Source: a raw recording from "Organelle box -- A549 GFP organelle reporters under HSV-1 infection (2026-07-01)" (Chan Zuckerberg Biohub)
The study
Live A549 human lung adenocarcinoma cells, each well carrying one GFP-tagged organelle marker, were left uninfected or infected with mCherry-tagged herpes simplex virus 1 (HSV-1) at MOI 3 and filmed on a spinning-disk confocal.

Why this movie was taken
It is one of 16 infected fields (well B6) for the CLTA marker; 9 uninfected fields (well A6) are the control. The collection records organelle reporters with and without infection; this field was not chosen for what it shows. Four panels of one field: top left, GFP-CLTA (clathrin-coated vesicles), a maximum projection that may not span the whole cell depth; top right, label-free phase reconstructed from brightfield, one plane; bottom left, viral mCherry, which fills infected cells, one plane; bottom right, Hoechst (DNA), one plane. Seven frames, at 0, 3, 6, 9, 12, 15 and 18 h after virus was added; no clock is printed. Scale 0.351 µm per pixel. Fluorescence is shown at gamma 0.7 with fixed contrast; the brightest parts can saturate. Bleaching, drift and focus are uncorrected. Cells can move, divide or detach unseen between frames, and fields of one well may overlap.

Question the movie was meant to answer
Do the clathrin marker, cell shape, nuclei and viral mCherry signal change over 18 h after HSV-1 is added, and if so when and in which cells?

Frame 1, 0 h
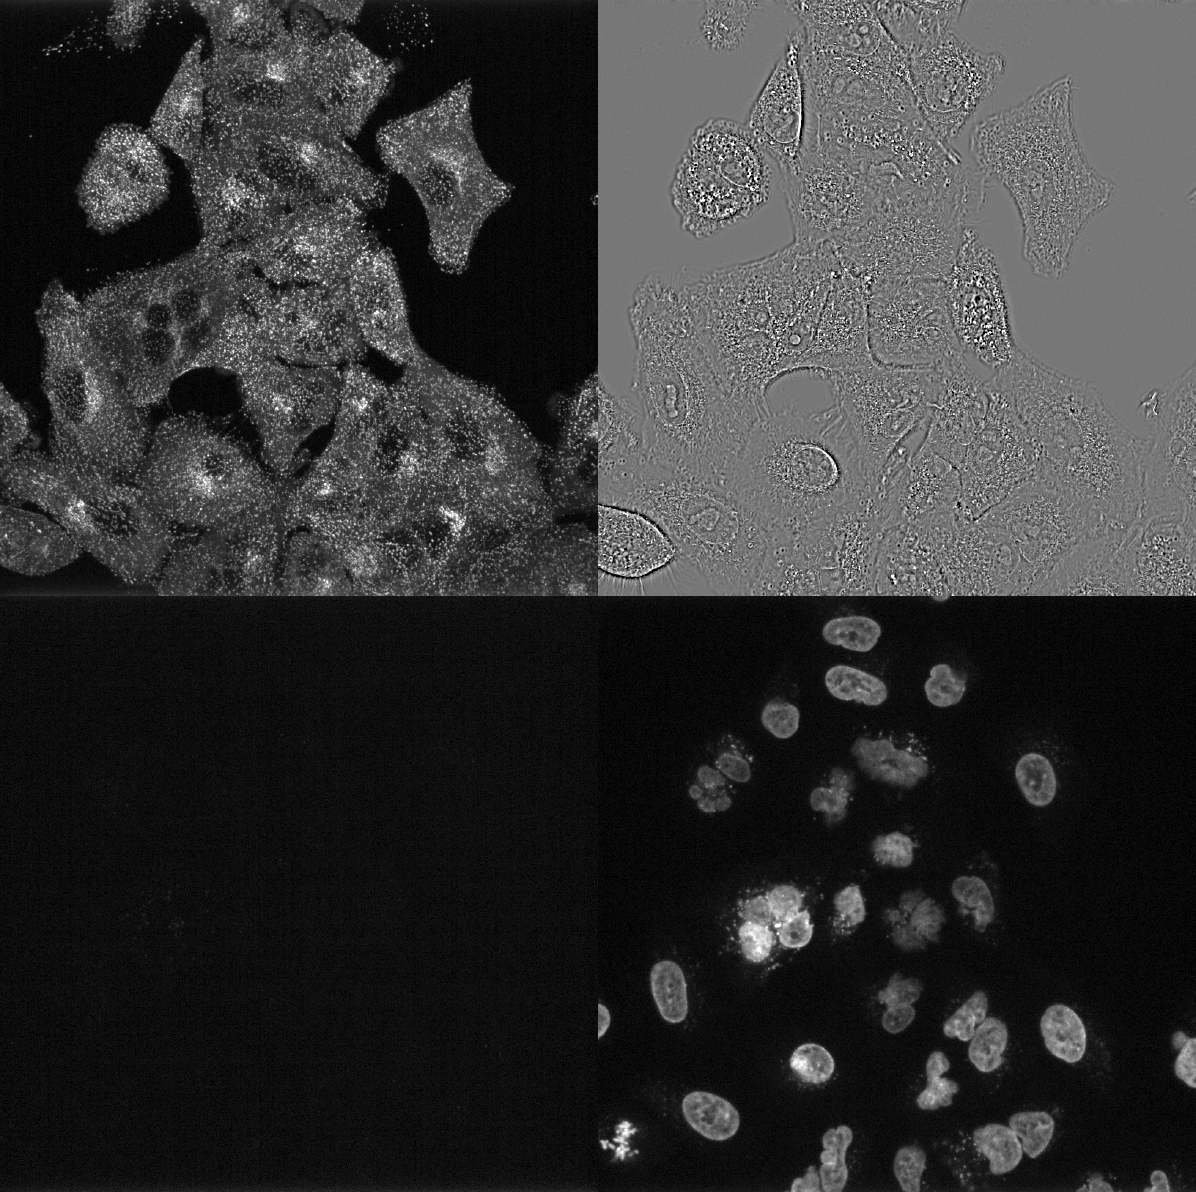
Clathrin shows its usual two pools in these A549 cells, and no viral gene expression is detectable yet. CLTA, a clathrin light chain, joins heavy chains in the lattices that bud vesicles from the plasma membrane during endocytosis and from the trans-Golgi network and endosomes during sorting. Both pools appear here: fine puncta are scattered across each spread cell, and a denser cluster beside many nuclei is probably Golgi and recycling endosomes. Whether vesicles are actually budding is not reported.

HSV-1 delivers its DNA to the nucleus, expresses its genes in a cascade and replicates there, then uses cytoplasmic membranes to envelop new particles. The experiment asks whether that takeover changes clathrin, nuclei and cell shape. At MOI 3, random delivery would infect about 95% of cells, though not in synchrony.

The mCherry channel is nearly empty, as expected before new viral protein accumulates. Its few faint specks lie over a multinucleate cell that also has Hoechst-positive cytoplasmic granules, so autofluorescent lysosomes are more likely than incoming virus.

The cells form a flat, cohesive island and vary before infection: some nuclei are smooth ovals, while others are lobed or multiple, so such shapes cannot later be credited to HSV-1. One rounded cell at the island's edge, with clumped DNA and retraction fibres, is probably in mitosis.

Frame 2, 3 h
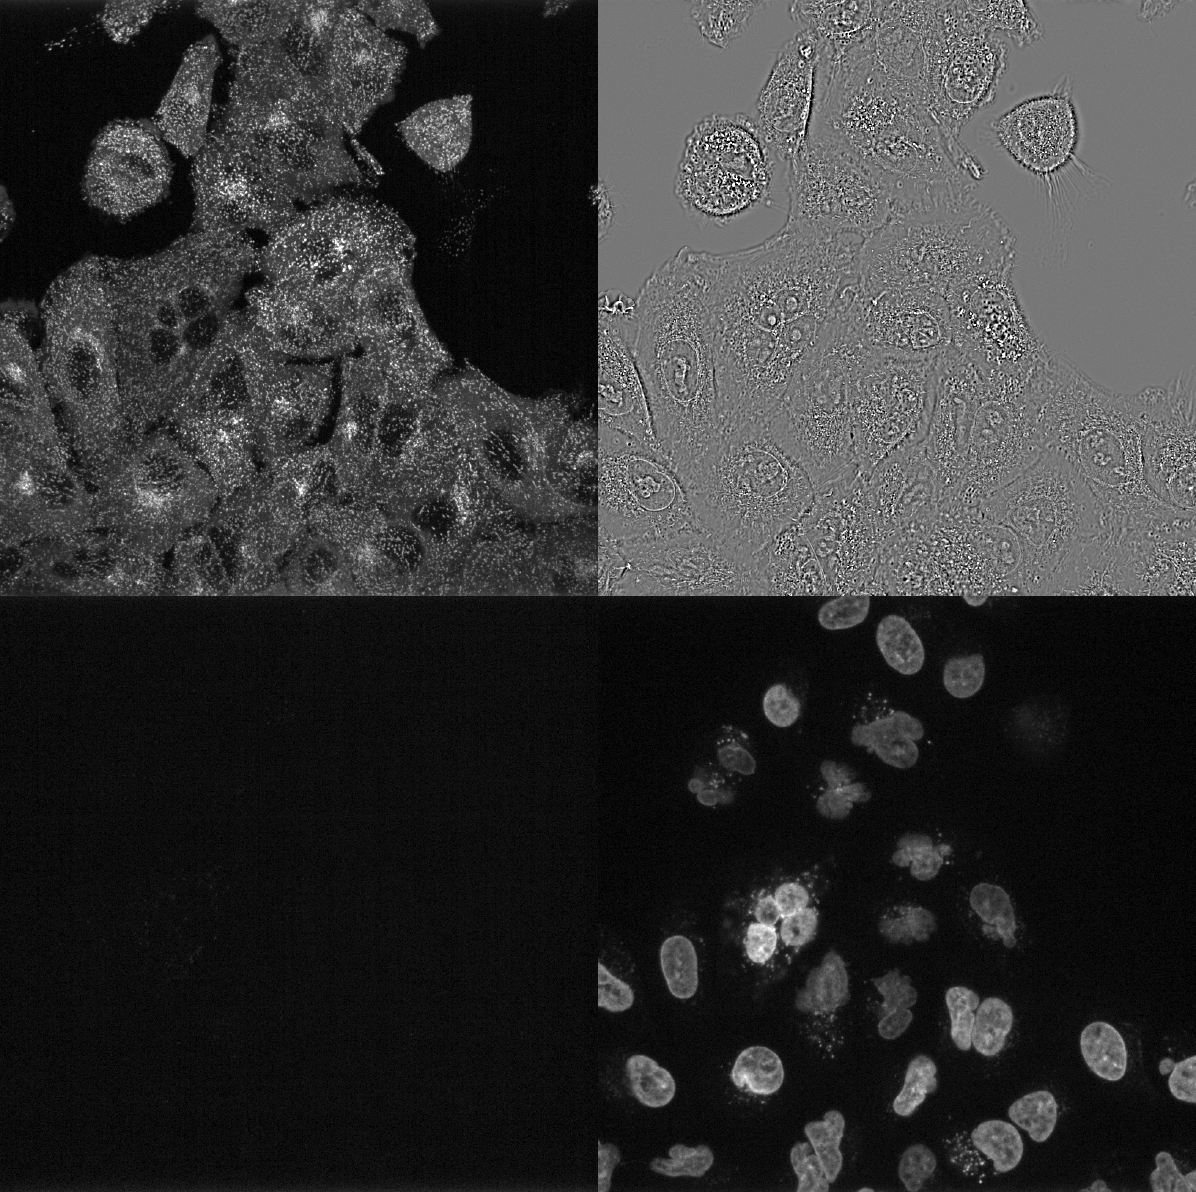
Three hours in, these cells still show no detectable viral expression: mCherry stays at background, with only the faint specks over the multinucleate cell. Virus may already be inside, with early genes active, but the reporter has yet to accumulate.

The clathrin system looks intact. CLTA keeps its scattered puncta, and many cells retain the dense juxtanuclear pool, so both endocytic and sorting coats probably persist.

Most shape changes look like ordinary cell behaviour. The island's cells spread and close the gap among them, as cells in uninfected fields also do over this interval. Below the gap, an already well-spread cell flattens its raised centre, and its nucleus becomes broader and dimmer. The isolated spread cell has instead retracted into a small, thick body, leaving retraction fibres and CLTA puncta on the substrate, probably in adhesive membrane remnants. Its nucleus is now only a blur because it has risen out of the Hoechst plane, so mitotic rounding, migration-related retraction and early detachment cannot be separated.

The earlier clumped-DNA cell is gone from its place; whether it divided or moved was not captured.

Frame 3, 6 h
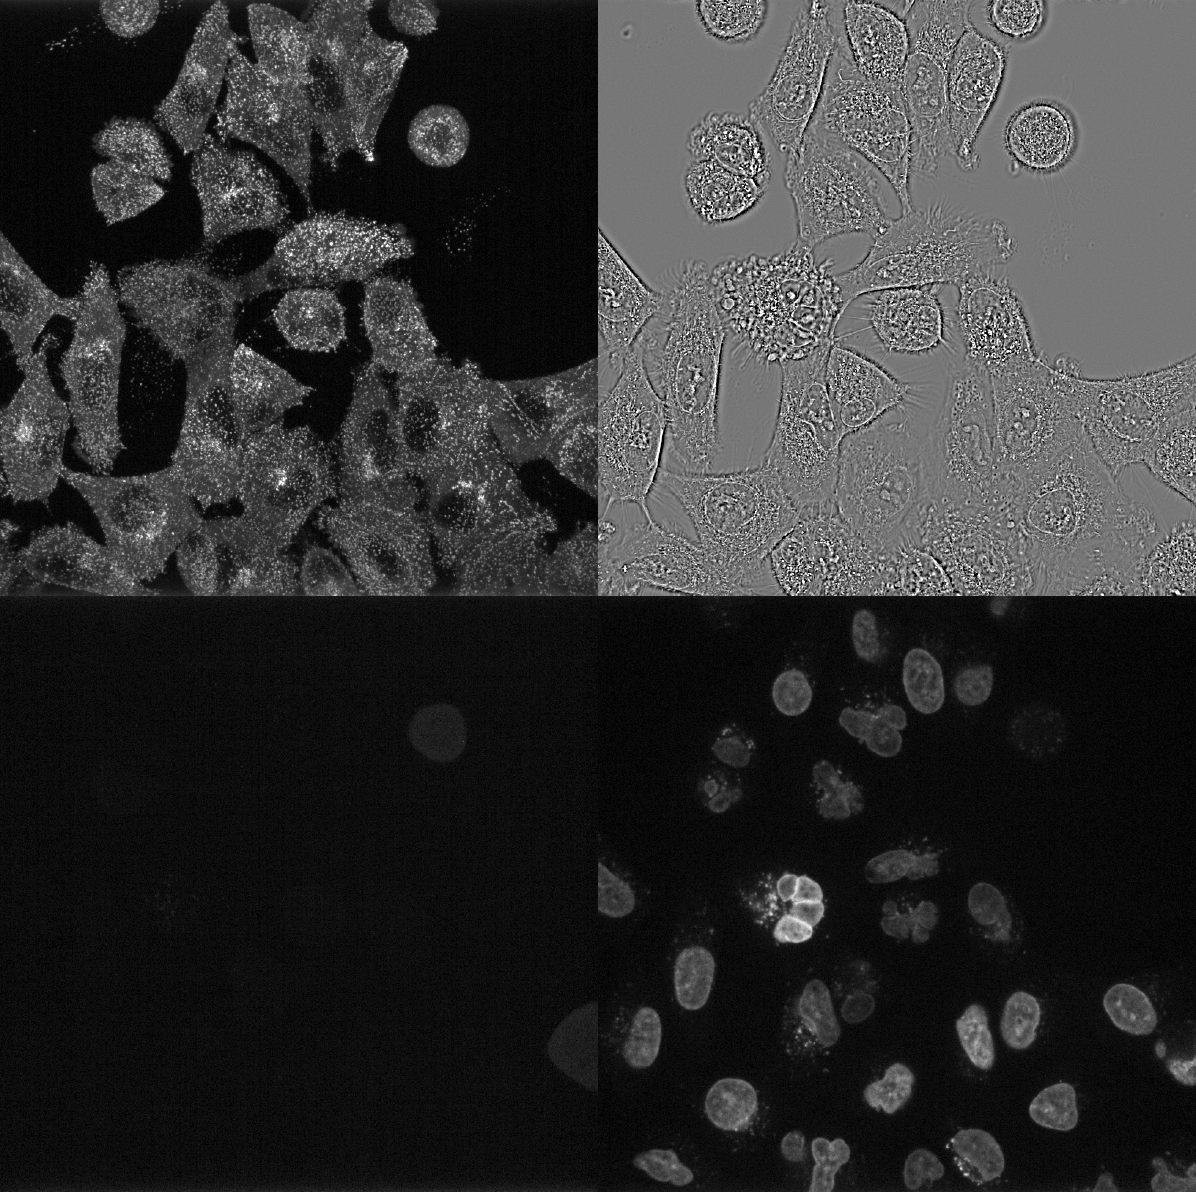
Viral gene expression first becomes detectable in this interval. mCherry now fills the isolated round cell beside the island and a still-attached cell at its edge, both faintly. One cell of the rounded left-hand pair and two newly contracted cells in the island's centre are only just above background. The isolated cell's signal makes infection a likelier reason for its retraction than mitosis, although its nucleus is still out of the Hoechst plane.

Meanwhile the island reverses its earlier spreading. Many cells narrow and pull apart, opening gaps crossed by retraction fibres and leaving CLTA puncta on the substrate. The multinucleate cell contracts strongly, its surface turning coarse and blebbed and its nuclei packing into a tight arc. Uninfected fields keep closing their gaps over the same hours, so ordinary culture or imaging stress is an unlikely cause. Most contracting cells still lack clear mCherry. HSV-1 can loosen adhesion and reorganise actin early, so infection below the reporter's threshold probably contributes, though differences between wells cannot be excluded.

Clathrin puncta persist, denser where cells have contracted and thickened, and several juxtanuclear pools remain, though fewer stand out. Most nuclei keep their earlier forms, with no clear viral remodelling yet.

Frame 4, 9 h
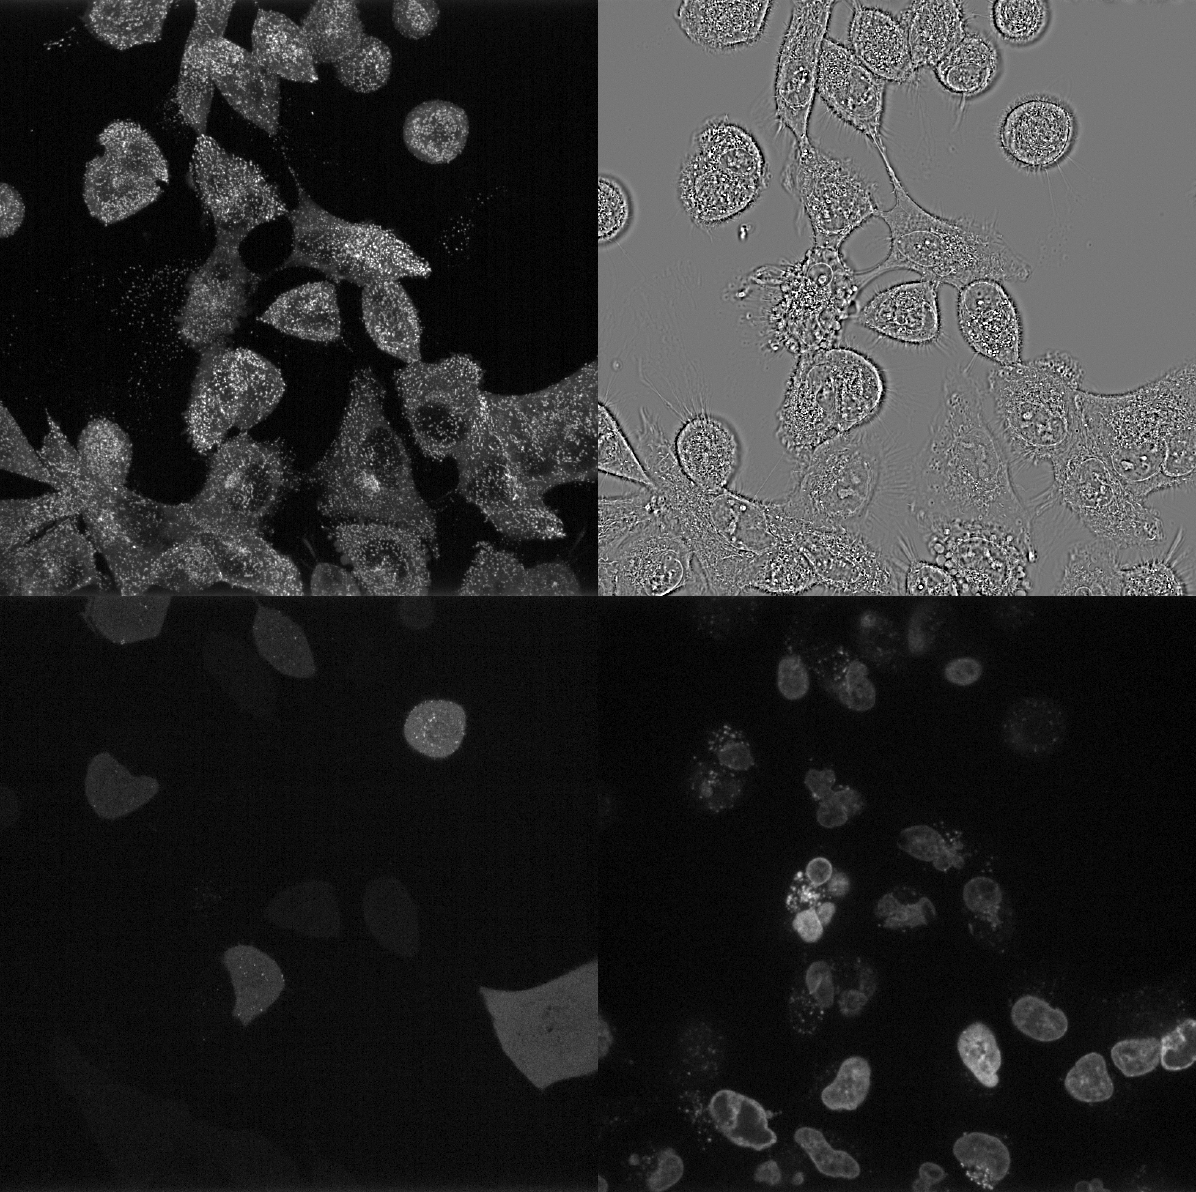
Viral gene expression is now spreading through the field, though unevenly. The two earlier positive cells brighten, and several more become mCherry-positive, some faintly. Of two touching cells, one can be positive and the other not, as in the rounded pair beside the island, which fits independent, unsynchronised infections.

The edge cell has probably fused with its neighbour. At 6 h a sharp border separated it from a flat mCherry-negative cell; now one outline encloses both nuclei at equal mCherry level. HSV-1 glycoproteins displayed on infected cells can fuse membranes, though lobed and multiple nuclei already existed here. The fused cell stays spread, while many new positives are compact and the multinucleate cell shrinks further without detectable mCherry, leaving CLTA puncta behind. Reporter level therefore does not predict rounding.

Two nuclei now have large Hoechst-poor areas ringed by brighter DNA: one in the strongly positive edge cell, the other in a faintly positive cell at the island's lower edge, where it was filled at 6 h. Replication compartments displacing host chromatin look like this (PMC6832731), making these the first probable nuclear effects.

Clathrin puncta persist, but compact juxtanuclear pools fall from about a dozen at 0 to 3 h to almost none, whereas a spread negative cell keeps one. Uninfected fields keep theirs, so bleaching is not the reason. HSV-1 can fragment the Golgi (PMC7948757), though puncta overlapping in thickened cells could mask some pools.

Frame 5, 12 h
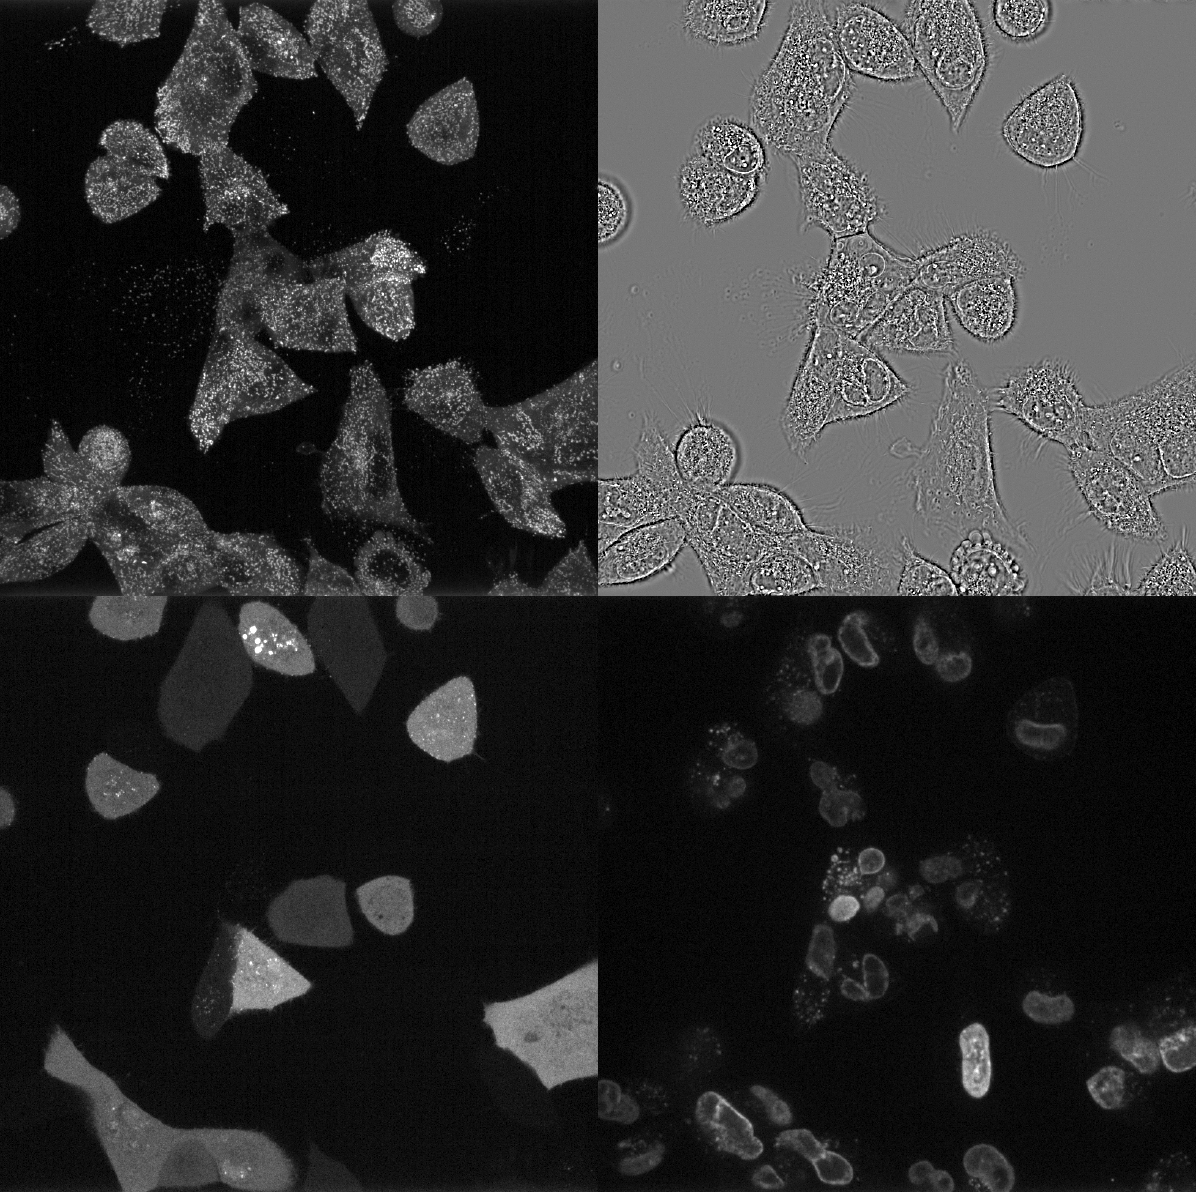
Viral expression rises steeply in this interval. Earlier positives brighten, and mCherry now fills several cells that were negative or barely detectable at 9 h, including much of the lower group. One compact cell at the top has gained intense mCherry bodies, several about 2 µm wide lying inside its nucleus within the Hoechst rim, with smaller ones just outside. Nuclear viral assembly sites, or aggregates of the tagged protein, probably explain the large ones. In the left-hand pair, by contrast, the granules lie beside the nuclei among Hoechst-positive granules, so lysosomal or autophagic uptake is possible there.

A second probable fusion has occurred near the top. A narrow negative cell and its faintly positive neighbour are now one smooth cell holding both sets of nuclei, with even mCherry throughout.

Nuclear remodelling looks more general. Several positive cells have Hoechst-bright rims around pale interiors, including the isolated former round cell, whose nucleus is back in plane. Expanding replication compartments that push chromatin outward probably explain this, whereas a spread mCherry-negative cell keeps a filled nucleus.

Shape does not follow a one-way path. The isolated positive cell and a small central one become angular, and the multinucleate cell spreads again without detectable mCherry, so its collapse was reversible contraction, not death.

CLTA puncta persist in strongly positive cells, so coats are not globally lost. Even the negative spread cell's juxtanuclear pool is less compact, so pool form does not simply follow reporter level.

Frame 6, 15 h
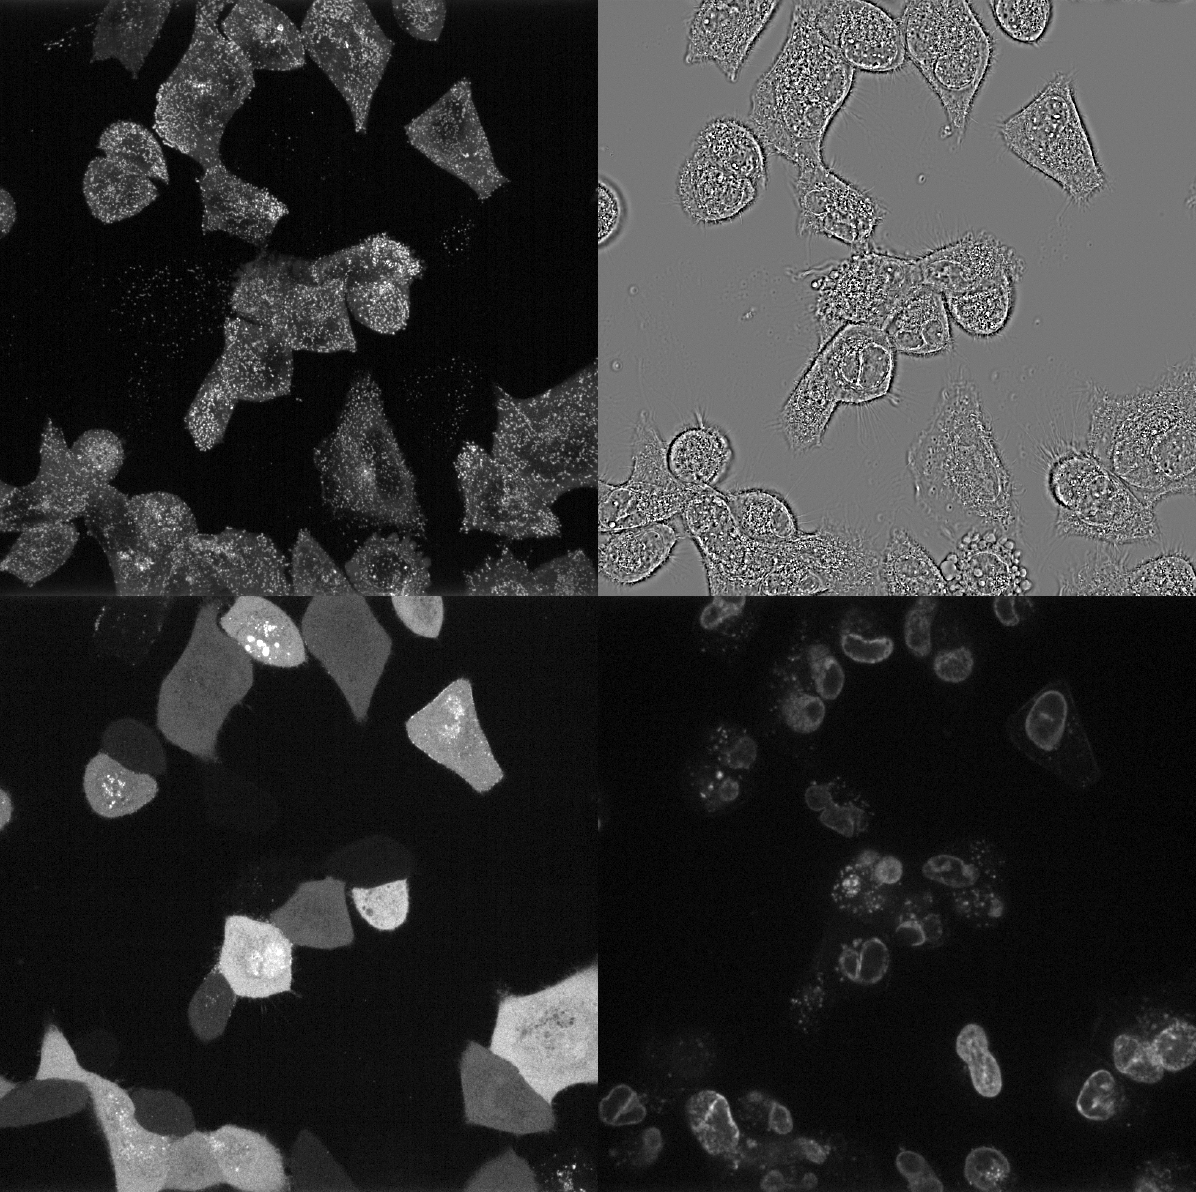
Infection now reaches most of the field. Established positives keep brightening, while several cells negative or barely detectable at 12 h, including the partner in the left-hand pair, gain faint to moderate mCherry. Late starts could reflect slower first infections or spread from neighbours.

Viral protein now accumulates inside more nuclei. In the isolated angular cell, mCherry granules lie within the pale interior of the nucleus, and the strongest island cell is brightest in its paired nuclei. Capsids assemble in HSV-1 nuclei, so assembly sites are likely, though the tagged protein is unknown. The left-hand pair's granules still lie beside the nuclei, so not every granule is nuclear. The isolated cell's nucleus has also opened from a flattened crescent into a large, rim-bright oval, consistent with expanding replication compartments.

The mCherry-negative spread cell keeps a filled but now clearly waisted nucleus. The multinucleate cell contracts and blebs again, and a trace of mCherry just above background now appears in it. A contracted cell to the right of the spread cell has moved against the fused edge cell, leaving CLTA puncta where it sat. At the upper left, a positive cell gives way to a nearly negative one; leakage and replacement cannot be separated. CLTA puncta persist throughout, so clathrin assembly evidently survives heavy viral expression.

